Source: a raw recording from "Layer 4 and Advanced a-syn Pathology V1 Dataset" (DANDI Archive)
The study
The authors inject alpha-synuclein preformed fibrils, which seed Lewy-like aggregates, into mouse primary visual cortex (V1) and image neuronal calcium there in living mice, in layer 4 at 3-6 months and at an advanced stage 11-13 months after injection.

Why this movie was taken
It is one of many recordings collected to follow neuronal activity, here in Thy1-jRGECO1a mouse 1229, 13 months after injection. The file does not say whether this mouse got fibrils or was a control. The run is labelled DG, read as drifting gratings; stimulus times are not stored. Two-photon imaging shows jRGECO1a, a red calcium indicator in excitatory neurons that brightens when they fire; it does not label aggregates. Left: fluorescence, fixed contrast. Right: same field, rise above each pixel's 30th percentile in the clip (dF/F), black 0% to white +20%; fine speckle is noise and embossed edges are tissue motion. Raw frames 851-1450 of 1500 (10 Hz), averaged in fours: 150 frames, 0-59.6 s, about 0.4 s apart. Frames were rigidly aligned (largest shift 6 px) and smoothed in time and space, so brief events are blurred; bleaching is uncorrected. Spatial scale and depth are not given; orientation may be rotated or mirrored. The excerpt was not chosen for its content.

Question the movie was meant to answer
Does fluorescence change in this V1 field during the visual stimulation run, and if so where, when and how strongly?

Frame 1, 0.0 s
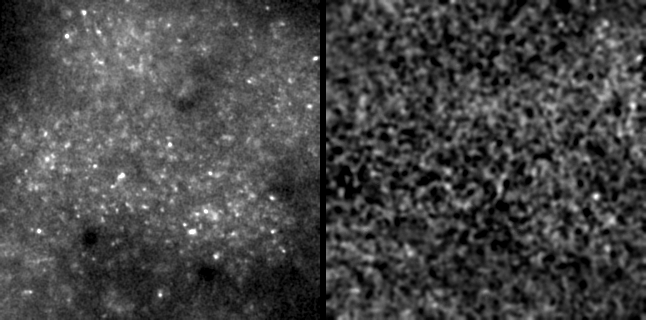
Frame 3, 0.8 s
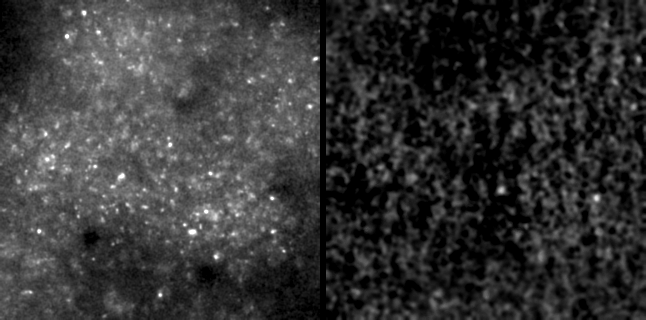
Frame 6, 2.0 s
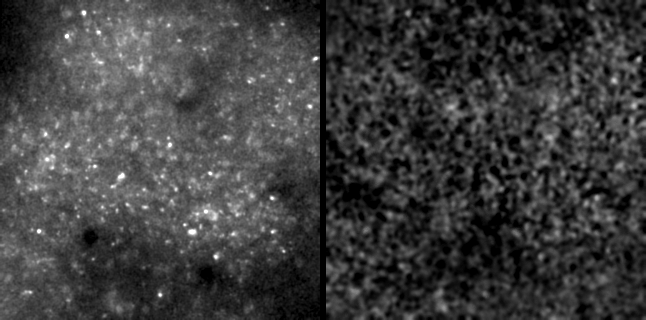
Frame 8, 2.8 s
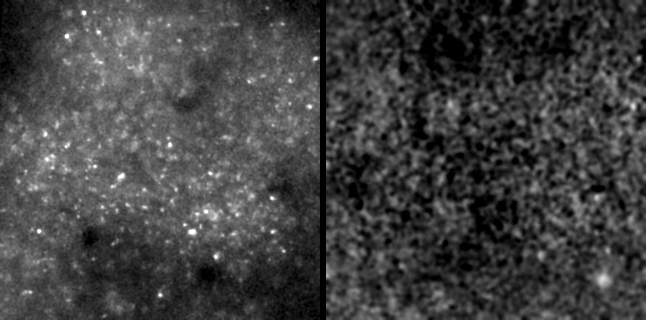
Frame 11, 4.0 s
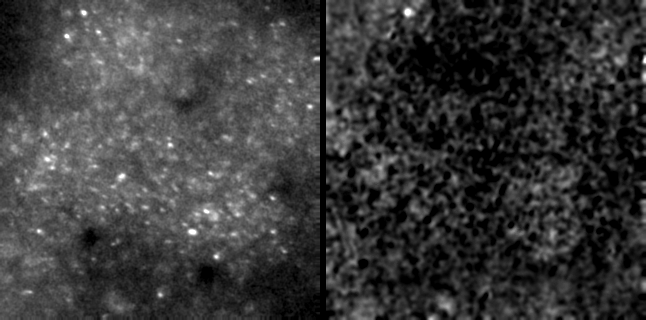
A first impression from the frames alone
Shared neuropil beat near 4 s whose timing errors cancel, as with an external clock. Seen: nearly the whole field rises and falls by a few percent. Listed peaks include 3.6, 7.2, 11.2, 15.6, 19.2, 23.2, 27.2, 30.4, 35.2, 39.6, 43.2 and 47.6 s. One early peak (30.4 s, 3.2 s after the last) is followed by a long gap to 35.2 s, which brings the series back on schedule. Inference: an internal arousal or vasomotor oscillator would tend to accumulate such errors, whereas gratings at fixed times would not. The earlier comparison, in which other grating runs share this phase and one spontaneous run does not, points the same way. Synaptic calcium, stimulus-linked arousal, haemodynamic absorption and screen light all remain possible.

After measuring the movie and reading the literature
A 4-second beat that follows the stimulus clock
In five of five grating recordings opened (three mice) the imaged patch of visual cortex brightens slightly every 4 seconds, at nearly the same point counted from the start of recording, and the one spontaneous recording opened does not, so this is most likely an ordinary response to gratings shown on a fixed schedule, although no stimulus times are stored to prove it.

No stimulus times, covered-screen run or same-mouse spontaneous run exist here, so the cause of this beat is inferred. What is seen is firm. Almost the whole imaged field of visual cortex brightens and dims together, with one spectral peak at 3.98 s, an amplitude near 1% and a third of the detrended variance. It occurs in 324 of 324 blocks and survives regression on motion and focus.

The first reader argued that an early peak followed by a long gap shows errors being corrected, as by an external clock. In this movie that argument fails to reach significance. The 12 listed peaks were selected from 19, shuffled intervals cancel as well 16% of the time, and a phase random walk is not rejected.

The conclusion is better supported by comparison. Five of five grating recordings, from three mice, carry the beat; their pooled spectrum peaks at 0.250 and 0.500 Hz, and one of one spontaneous recording lacks both. All five beats peak 0.1 to 0.8 s after a multiple of 4 s counted from the start of acquisition. The four recordings that did not suggest the test agree by themselves (p=0.017), as do three mice taken as single units (p=0.028). Counted from the start of each excerpt the agreement disappears (p=0.36), so excerpting and averaging are unlikely to have made it. An internal rhythm cannot know when the microscope started.

Several results weaken this. A random walk is individually rejected in only two of five recordings, and the pooled result falls to p=0.046 without those two. Phase agreement as high also occurs at 0.32 and 0.46 Hz, so it counts only with the power peak. The main movie leads the shared waveform by 0.4 s and 663 lags by 0.4 s. The spontaneous recording is one, from another mouse, and could hide a beat as small as that in 701. Field-wide coherence is also high without gratings.

The mechanism is untested. Brighter tissue generally modulates more in four of five recordings, which fits calcium in nerve processes better than screen light; 663 does not show this. Arousal and blood absorption remain possible contributors.

Widespread, reliable grating-driven neuropil is already described in mouse V1 (PMC5519560). What remains new is only a way to estimate the missing stimulus schedule, for these five recordings. Treatment is unknown, so nothing here bears on fibrils.

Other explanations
As source of the beat (sharing the remaining 10%): internal arousal or slow-wave rhythm, about 6%. For: coherent, uneven intervals, and this movie alone cannot reject it. Against: phase tied to acquisition start, pooled 0.250 and 0.500 Hz peaks, absence in 1 of 1 spontaneous run. Vasomotion or breathing alias, about 2%; same evidence against. Averaging, excerpting or chance, about 2%: the spontaneous run had the same processing without a peak, and phases do not follow excerpt start.
As mechanism, given a clock (neural calcium 75%): stimulus-linked arousal or movement about 10%; motion regression leaves the beat but lowers it, in 613 from 1.68 to 1.03% and in 655 from 2.02 to 1.62%, and behaviour is not recorded. Screen light in the detector about 10%: a pure leak should modulate all pixels equally, but raw modulation grows from the dimmest pixels in 4 of 5 runs (main 1.5 to 4.7; 655, 613, 701 also, though these fall again at the very brightest pixels); 663 is nearly flat (block slope 0.0004, intercept 1.94), so leak is open there, and the main movie keeps an intercept of 0.85. Stimulus-linked blood absorption about 5%; not testable without a reference channel.

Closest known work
Nearest: PMC5519560 (passages opened), two-photon neuropil responses to moving gratings in mouse V1 layer 2/3: strongly modulated, more reliable than neighbouring cells, with noise correlations coherent to at least 200 um. Same: a widespread grating-paced neuropil signal. Differs: OGB/GCaMP6s, known times (0.5-0.6 s gratings, 1.5 s grey), no fibrils. Left as new: only that such a beat appears in these jRGECO1a recordings and lets the missing schedule be estimated.
PMC6181368 (passages opened): Thy1-jRGECO1a V1 cells respond to drifting gratings, many at the grating's 1 Hz; indicator accumulates in lysosomes, which may explain stable bright dots. Differs: somatic, anaesthetised, no field beat.
PMC10684504 (passages opened): awake V1, 3 s gratings with 6 s grey; another indicator and timing, so it does not identify this protocol.
PMC8643497 (passages opened): cortical imaging after striatal fibril seeding; no V1 grating result in the passages read.

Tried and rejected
Interval autocorrelation and clock-fit residuals on the listed peaks: not significant (p=0.16). In-plane motion and focus as main cause: rejected. Recurrence of spatial pattern at a fixed cycle lag: none consistent. Beat in local ROIs beyond their surround: ratio at 0.25 Hz exceeds all other frequencies clearly only in 655 (1.74 against 1.16), marginally in main and 613, not in 663 or 701, so the signal is mostly diffuse. Free-band AR surrogates: p=0.05 to 0.55 across grating runs. Folding all 1500 raw frames: impossible, 600 are decoded per file.

